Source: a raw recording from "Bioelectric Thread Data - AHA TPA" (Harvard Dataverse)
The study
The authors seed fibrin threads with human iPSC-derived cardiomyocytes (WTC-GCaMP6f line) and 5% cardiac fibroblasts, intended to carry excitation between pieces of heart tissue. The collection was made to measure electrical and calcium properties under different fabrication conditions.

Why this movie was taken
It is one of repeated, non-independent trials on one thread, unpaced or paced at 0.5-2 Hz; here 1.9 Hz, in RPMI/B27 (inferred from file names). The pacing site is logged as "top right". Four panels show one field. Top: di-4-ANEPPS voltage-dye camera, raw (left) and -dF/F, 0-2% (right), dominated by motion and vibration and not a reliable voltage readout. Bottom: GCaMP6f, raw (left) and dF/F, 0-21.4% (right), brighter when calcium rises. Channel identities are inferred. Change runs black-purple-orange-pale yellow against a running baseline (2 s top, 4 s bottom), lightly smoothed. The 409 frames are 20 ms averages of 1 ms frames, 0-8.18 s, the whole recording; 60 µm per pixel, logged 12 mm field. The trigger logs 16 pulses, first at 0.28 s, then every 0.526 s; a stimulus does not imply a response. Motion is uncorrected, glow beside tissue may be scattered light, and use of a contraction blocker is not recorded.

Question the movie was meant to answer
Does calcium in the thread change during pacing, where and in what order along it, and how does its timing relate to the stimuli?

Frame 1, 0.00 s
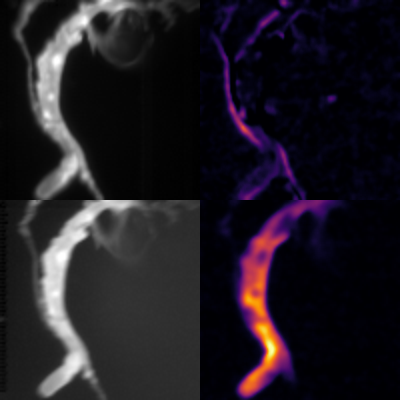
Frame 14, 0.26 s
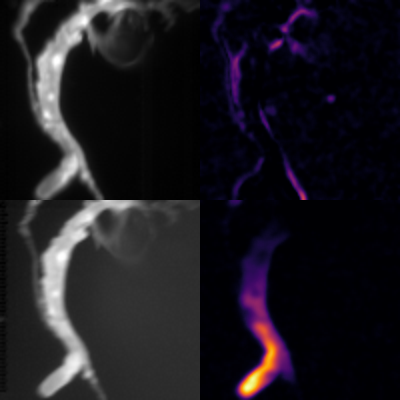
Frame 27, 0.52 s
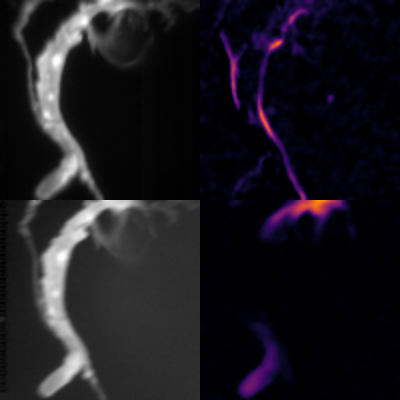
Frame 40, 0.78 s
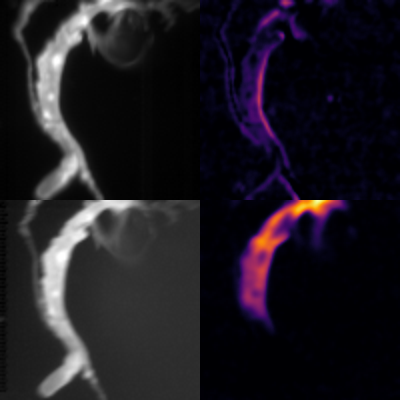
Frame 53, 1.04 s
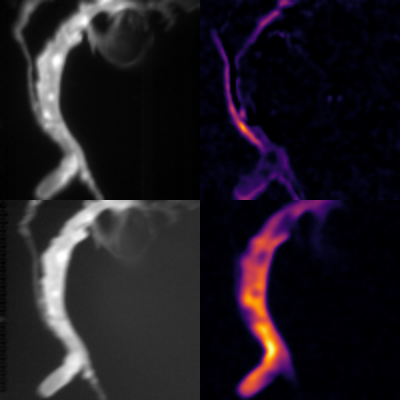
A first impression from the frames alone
A weak signal inside the thread in the voltage channel moves down with the beat and may be partly real depolarization. The notes treat the voltage panel as edge motion only. The frames also show a fainter fill across the thread body. It lies in the upper-middle thread at 0.68-0.78 s, reaches lower by 0.92 s, and is in the lower bend and branch at 1.04 s, when the middle has lost it although its calcium is still high. Similar fills recur at 1.86, 3.97, 6.07, 7.00 and 8.18 s, and in the branch at 2.09 and 5.29-5.37 s. Small holes in the fill seem to match the bright spots of the raw image. A fluorescence fall is the sign expected for depolarization in this dye display, and simple GCaMP bleed-through should go the other way. Inference: some action-potential signal may be recoverable. If so, the middle-thread fill lasts only about 0.3 s, shorter than the pulse interval, which would complicate the explanation of skipped pulses by long action potentials. A travelling contraction or focus shift could give the same order.

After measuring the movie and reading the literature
Real electrical signal hides in the "motion" channel
In one lab-grown heart-cell thread, a camera view written off as showing only movement also carries a faint wave, most likely electrical, that reaches each point just before calcium rises there.

Heart muscle depolarises first, then calcium rises, then it shortens. The record for this thread warns that the voltage-dye panel is mostly movement. The first reader saw a faint fill inside the thread and suggested part of it is real depolarisation. The fill is there, and depolarisation is the best explanation, but two limits come first. No blocker, ratiometric or electrode recording exists to decide it. And one fit, allowing both a constant offset and a sharpness change, removes the signal (0.01%, 8 of 16 sites). That fit barely separates an offset from a brightness change, so I read it as uninformative rather than fatal; it does lower my confidence.

The fill appears in the upper and middle thread, then in the bend and branch, and is present in the raw camera panel. Fitting each frame locally for shift, stretch and brightness leaves a 0.11-0.26% step that travels down the thread over about 0.45 s; calcium reaches half its rise 0.08-0.14 s later at seven of seven sites. The steepest fall leads the steepest calcium rise in 112 of 112 site-beats here and 379 of 384 over six movies. A search that ignored calcium found its largest rises just before local calcium in 374 of 384. The lead is only a few 20 ms frames.

Movement is the serious rival. Uncorrected, measured motion alone can mimic the whole signal; after the fit it leaves at most 0.02% in this movie and 0.10% in the worst other one. Pixels on opposite brightness slopes change alike, which sideways motion cannot do, and a sharpness or blur term alone leaves the step. Contraction should trail calcium. Thickness change was not tested. Bright specks respond about half as much, which explains the holes.

All five other movies repeat it, but they show one preparation. In the two unpaced ones, with one analysable beat each, the wave starts mid-thread and the voltage order follows.

Timing is firmer than duration. The 80% duration is about 0.41 s, or 0.48 s after removing a late calcium-shaped component. So a short fill does not rule out long action potentials as the cause of skipped pulses: the skipped pulse arrives about 0.43 s after the upstroke at the topmost site, before 80% recovery, and 14 of 14 such pulses gave no rise as large as any effective one. Refractoriness remains an inference; the pacing site is out of view, and the expected rate effect appears only after correction.

The nearest paper opened pairs a related dye with GCaMP3 in stem-cell grafts under blebbistatin; recovery from moving hearts is established. What remains new is practical: activation times can be read from this thread's discounted channel.

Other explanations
1. Travelling contraction, thickness, out-of-plane or local light change, about 12%. For: uncorrected motion gives steps as large as the signal; the offset + sharpness fit removes it; thickness untested. Against: it leads calcium in 379/384 site-beats where contraction should trail; equal on opposite gradients; sharpness or blur alone does not remove it. Whole-field lamp flicker would not travel.

2. GCaMP bleed-through as the upstroke, about 1%: wrong sign, wrong shape, leads calcium. A late component of -0.004 to -0.010 %V per %Ca fits the undershoot; residual strain could give the same.

3. Baseline, display or repeated-frame artefact, about 1%: present in the raw panel; no repeated or shared frames.

4. Camera timing offset, about 1%: sync 0 to +1 frame at the better sites, poor at others. It could not explain the signal, only the lead.

On skipped pulses, the reader thought a 0.3 s fill would weaken the long-action-potential account. It need not: 0.3 s is close to D50. At the topmost site the skipped pulse comes about 0.43 s after the upstroke and D80 there is 0.48 s.

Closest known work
NEAREST: PMC7523067 (opened in passages): simultaneous GCaMP3 and di-2-ANEPEQ optical action potentials in hESC-cardiomyocytes. Same: styryl voltage dye paired with a GCaMP in stem-cell cardiomyocytes. Differs: grafts in guinea-pig hearts, blebbistatin, different dye.

PMC7264405 (opened in passages): di-4-ANEPPS waves recovered from beating rabbit hearts by motion tracking plus ratiometry; notes residual artefacts after tracking alone. Differs: whole heart, ratiometric.

PMC13370694 (opened in passages): tracking alone leaves APD80 biased against monophasic recordings. Supports distrusting durations here.

PMC10952556 (opened in passages): review; cites ratiometric di-4-ANEPPS in hiPSC-cardiomyocytes.

PMC9830584 (opened in passages): voltage and calcium mapping in hiPSC-cardiomyocyte layers; APD80 about 0.75 s at 0.5 Hz, shortening with rate.

PMC10528042 (abstract only): iPSC-cardiomyocyte fibrin fibres for AV block; the returned abstract does not mention voltage mapping.

LEFT AS NEW: only that this thread's discounted voltage panel yields activation times that lead calcium.

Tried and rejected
Circular-shift null: unusable, because shifts realign beats (99th percentile 0.21%, equal to the real median); replaced by the off-beat null. Side fibre and loop as non-excitable controls: unusable, noisy with 3-8% calcium signal. V-versus-Ca timing slope 0.84-1.01: not used as strong evidence, because the search window follows calcium; replaced by the calcium-blind search. Motion-onset comparison: speed traces too noisy. Offset + sharpness fit: result against, reported above; poorly conditioned. Recovery of an injected uniform 0.25% step was exact in every model, but this is guaranteed by linearity and is no validation. Durations without crosstalk removal: unreliable. First runs of two scripts failed and were fixed.

